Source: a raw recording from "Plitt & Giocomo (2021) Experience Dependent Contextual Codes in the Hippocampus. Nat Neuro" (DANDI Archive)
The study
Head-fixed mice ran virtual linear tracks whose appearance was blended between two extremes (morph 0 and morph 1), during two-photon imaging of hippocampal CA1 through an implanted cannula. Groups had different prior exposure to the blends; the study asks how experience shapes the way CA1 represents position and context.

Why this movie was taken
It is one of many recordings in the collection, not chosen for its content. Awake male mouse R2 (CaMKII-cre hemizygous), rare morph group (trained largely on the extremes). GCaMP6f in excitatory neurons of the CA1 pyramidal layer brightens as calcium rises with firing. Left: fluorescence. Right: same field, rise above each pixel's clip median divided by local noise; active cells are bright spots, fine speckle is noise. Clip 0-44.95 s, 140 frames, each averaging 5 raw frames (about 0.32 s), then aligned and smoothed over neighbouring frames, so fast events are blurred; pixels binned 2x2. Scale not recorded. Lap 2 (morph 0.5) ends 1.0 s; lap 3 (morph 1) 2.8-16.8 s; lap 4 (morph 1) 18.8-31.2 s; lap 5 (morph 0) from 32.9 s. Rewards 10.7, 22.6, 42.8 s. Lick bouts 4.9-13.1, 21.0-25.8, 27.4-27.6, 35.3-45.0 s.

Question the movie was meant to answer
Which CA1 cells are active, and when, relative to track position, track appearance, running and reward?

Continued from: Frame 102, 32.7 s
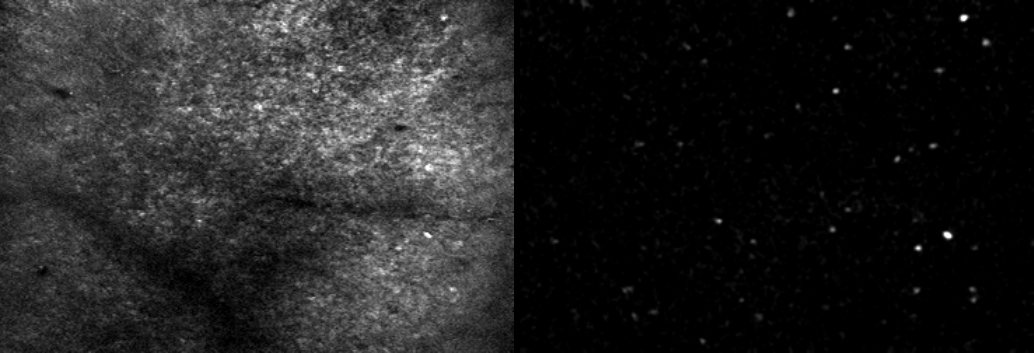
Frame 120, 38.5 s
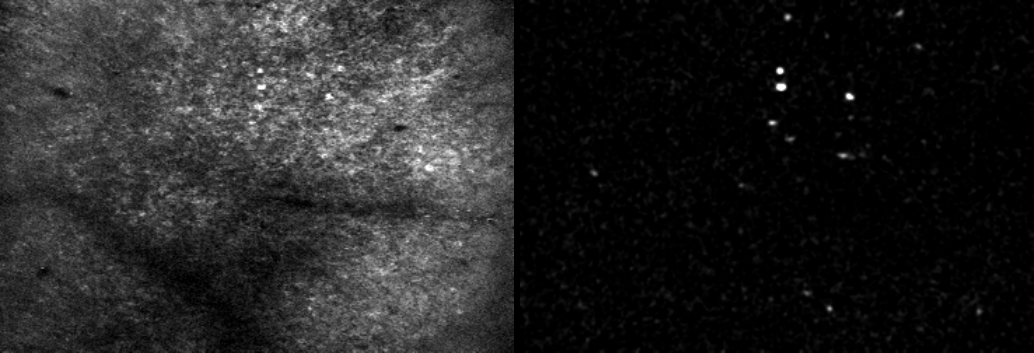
In the first morph 0 lap, scattered pyramidal cells still replace one another, but they are a different set from that of the morph 1 laps. Over roughly the first 235 cm, none of the 38 cells active here was active over the same stretch of lap 3, where about seven would be expected by chance, and only two were in lap 4. The two morph 1 laps share fourteen. This is what remapping between track appearances predicts, although one lap of morph 0 cannot exclude lap-to-lap variability. The intense gap cell is near baseline by 33.6 s, so it does not carry on into this track.

Recruitment is also patchier. A cell just below the large vessel-like band is bright only briefly, and two widely separated cells are very strong at 35.3 to 35.6 s and gone by 36.5 s, consistent with short bursts. One was already weakly active at 34.6 s, before licking began at 35.3 s.

The layer then thins to about five weakly active cells from 36.5 to 37.5 s, although licking continues and no reward has come. The mouse is still moving, covering 235 to 303 cm between 36 and 38 s at a mean of 34 cm/s, so stopping does not explain this dip; few imaged cells may code this stretch of morph 0. By 38.5 s two neighbouring somata and a third cell are intense, with weaker companions, so firing resumes selectively.

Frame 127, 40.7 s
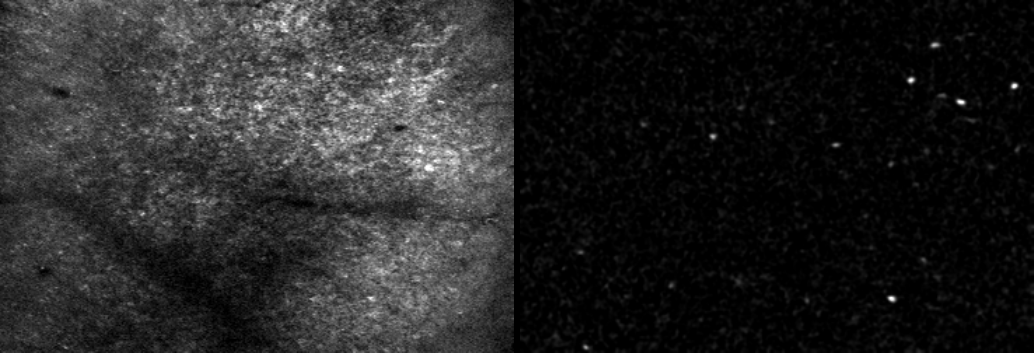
The firing that resumed in the morph 0 lap moves on to a weaker set of pyramidal cells as the mouse, already slowing, approaches the reward at 42.8 s. The cells stop one at a time. In the intense neighbouring pair, one soma fades from 39.1 s and is faint by 39.8 s, while its partner stays strong to 39.5 s and is gone by 40.1 s. A cell beside them, only moderate at 38.5 s, is intense from 38.8 to 39.8 s, so it probably fired repeatedly before its calcium decayed. The third intense cell fades as its close neighbour rises, with both visible at 39.5 s.

By 40.1 s new cells in other parts of the layer have taken over, two of them staying bright to 40.7 s, when another joins. This ordered turnover during unbroken licking, before reward, fits successive place fields. Recorded position creeps from 303 cm at 38 s to 354 cm at 40 s and 367 cm at 42 s, and mean speed drops from 15 to 6 cm/s. Slow progress thus still recruits new cells, and speed alone does not set how strongly they fire: this set is brighter than the one at 37 s, when the mouse was running faster.

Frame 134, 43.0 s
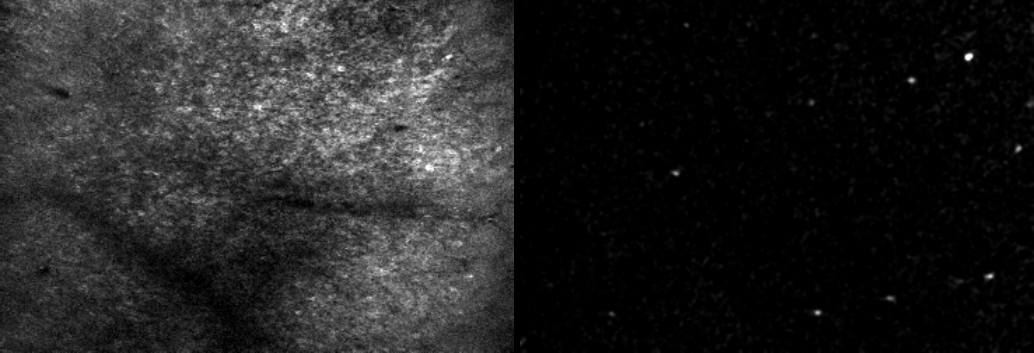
The pyramidal layer thins again before reward, and a small new set builds as reward arrives at 42.8 s. The cells active at 40.7 s stop at different times: several fade by 41.4 s, while one stays bright until then and is faint by 42.0 s, when almost the whole layer is quiet. As in lap 4, this thinning precedes delivery. Here the mouse has all but stopped, at a recorded mean of 6 cm/s over 40 to 42 s and with position changing only from 367 to 370 cm after 42 s, so loss of forward movement explains it better than reward itself.

One cell is barely visible at 41.1 s, climbs modestly to 42.4 s and is the strongest by 43.0 s. Its onset cannot be a response to delivery; it may code the reward approach or stopping place. Frame smoothing leaves unclear whether reward boosted its later surge. Another soma, bright at 40.7 s and faint by 42.0 s, recovers from 42.4 s, so it probably fired twice. A few scattered cells join by 43.0 s, again without a layer-wide reward burst.

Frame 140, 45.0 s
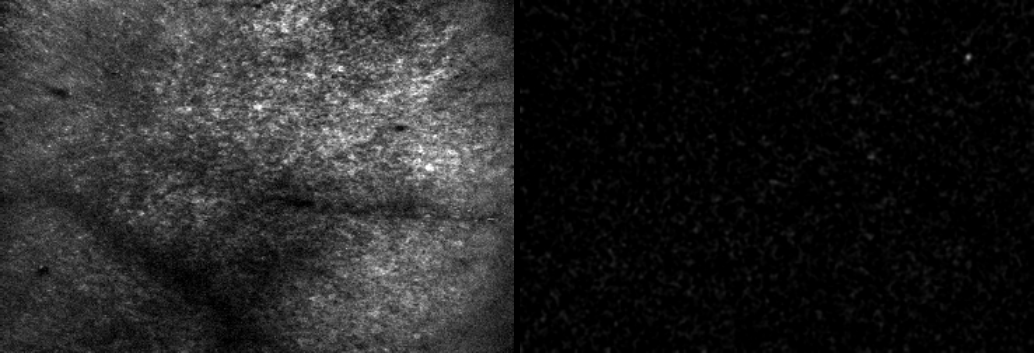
The CA1 layer falls almost silent after the third reward, and one pyramidal cell outlasts the rest. The small set active at delivery stops cell by cell: those below the large vessel-like band are faint by 43.3 to 43.7 s, and the others are at or near baseline by 44.0 s, as expected once firing ends and GCaMP6f decays. The cell that began rising before reward stays bright to 44.0 s, weakens by 44.3 s and remains faintly active at 45.0 s. Its lingering signal probably reflects some continued firing, perhaps coding the stopping place or consumption. It is not the cell that stayed on after the lap 4 reward, so no single cell marks every reward.

Licking continues, so it again fails to sustain the wider sequence. The lull has now accompanied rewards about 8, 4 and 10 s into their laps, in both morph 1 and morph 0, so it tracks reward or stopping rather than elapsed time or appearance. Recorded speed is 0 cm/s over 42 to 44 s at 370 cm: the mouse has stopped, probably to drink. Stopping and reward coincide each time, so they cannot be separated here. The clip ends before any restart.

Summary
CA1 pyramidal cells integrate CA3 and entorhinal input under strong inhibition, so only a scattered few fire at once. GCaMP6f reports their bursts with a lag. Across lap 3 (2.8-16.8 s), cells replaced one another in staggered, overlapping steps. Most signals lasted about a second or less, while some cells probably kept firing for longer. Close neighbours often switched separately, so timing is set cell by cell. The sequence collapsed as the mouse stopped at the lap 3 reward (10.7 s), leaving the layer almost quiet by 12.3-12.9 s, and rebuilt from 13.6 s as it set off again. Lap 4 repeated part of lap 3's sequence, thinned just before its earlier reward (22.6 s), when one cell stayed intense to 26.5 s, and restarted weakly by 26.5-27.8 s. The gaps between laps were thinner than the laps but not silent. In morph 0, a largely different set of cells fired, with a dip near 36.5 s, a strong set at 38.5 s, thinning by 42.0 s before reward, and near silence by 45.0 s. No layer-wide reward burst appeared.

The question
Largely answered for this clip, with few laps. Which cells are active, and when, is clear: compare the sets at 7.8, 15.5 and 27.8 s.

Position: over the first 240 cm, fourteen cells fired in both morph 1 laps and peaked in nearly the same order (rank correlation about 0.8). That number of shared cells alone is only modestly above chance (about ten expected), and most cells fired in one lap only. One cell fired near 280-300 cm in both laps, although the lap 4 pause put it about 3 s later in the lap, which favours position over a clock.

Appearance: over the same stretch, the morph 0 lap shared no cells with lap 3 (about seven expected by chance) and two with lap 4. This fits remapping, but rests on one incomplete lap. In other recordings of this dataset, matching positions in morph 0 and morph 1 laps likewise activated dissimilar sets, while two morph 0 laps of one mouse were clearly similar; in a mouse from the frequent morph group, two morph 0 laps were not.

Running: on average about 5 cells were active below 10 cm/s and 12 above 30 cm/s. Activity also rose with speed in three of four other recordings.

Reward: each stop coincided with a reward, so the two cannot be separated. A few cells may be reward- or stop-related (23.0-26.5 s, 42.4-45.0 s). Licking alone did not sustain the sequence.

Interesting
1. One cell stayed intense for about 3.5 s while the mouse stood at 244 cm after the lap 4 reward. It was silent when the mouse ran past that place in lap 3 and at the other two rewards. It may code stopping at that place, as some CA1 place cells keep encoding location during immobility in other head-fixed mice [PMC13400744]. The prolonged signal is clear; its meaning is uncertain. Many laps with rewarded and unrewarded stops at several places would separate these.

2. A cell that led the start of both morph 1 laps fired again at 23.6-24.3 s, during the pause far from the start. During pauses, rat place cells join replay of experienced trajectories [PMC11932692], but this cell also fired weakly near 180-230 cm, so a second field is equally possible. The firing is certain, replay only a guess. Recording ripples alongside faster imaging would test it.

3. Touching or adjacent somata sometimes started together but stopped separately (5.5-6.5 s, 38.5-40.1 s). One of them returned in lap 4 while its partner stayed almost silent. Other work in freely moving mice found neighbouring place cells no more alike than distant ones [PMC12933062], so the shared onsets may be chance overlap. Many-lap pairwise correlations against distance, with neuropil correction and shuffled controls, would test it.

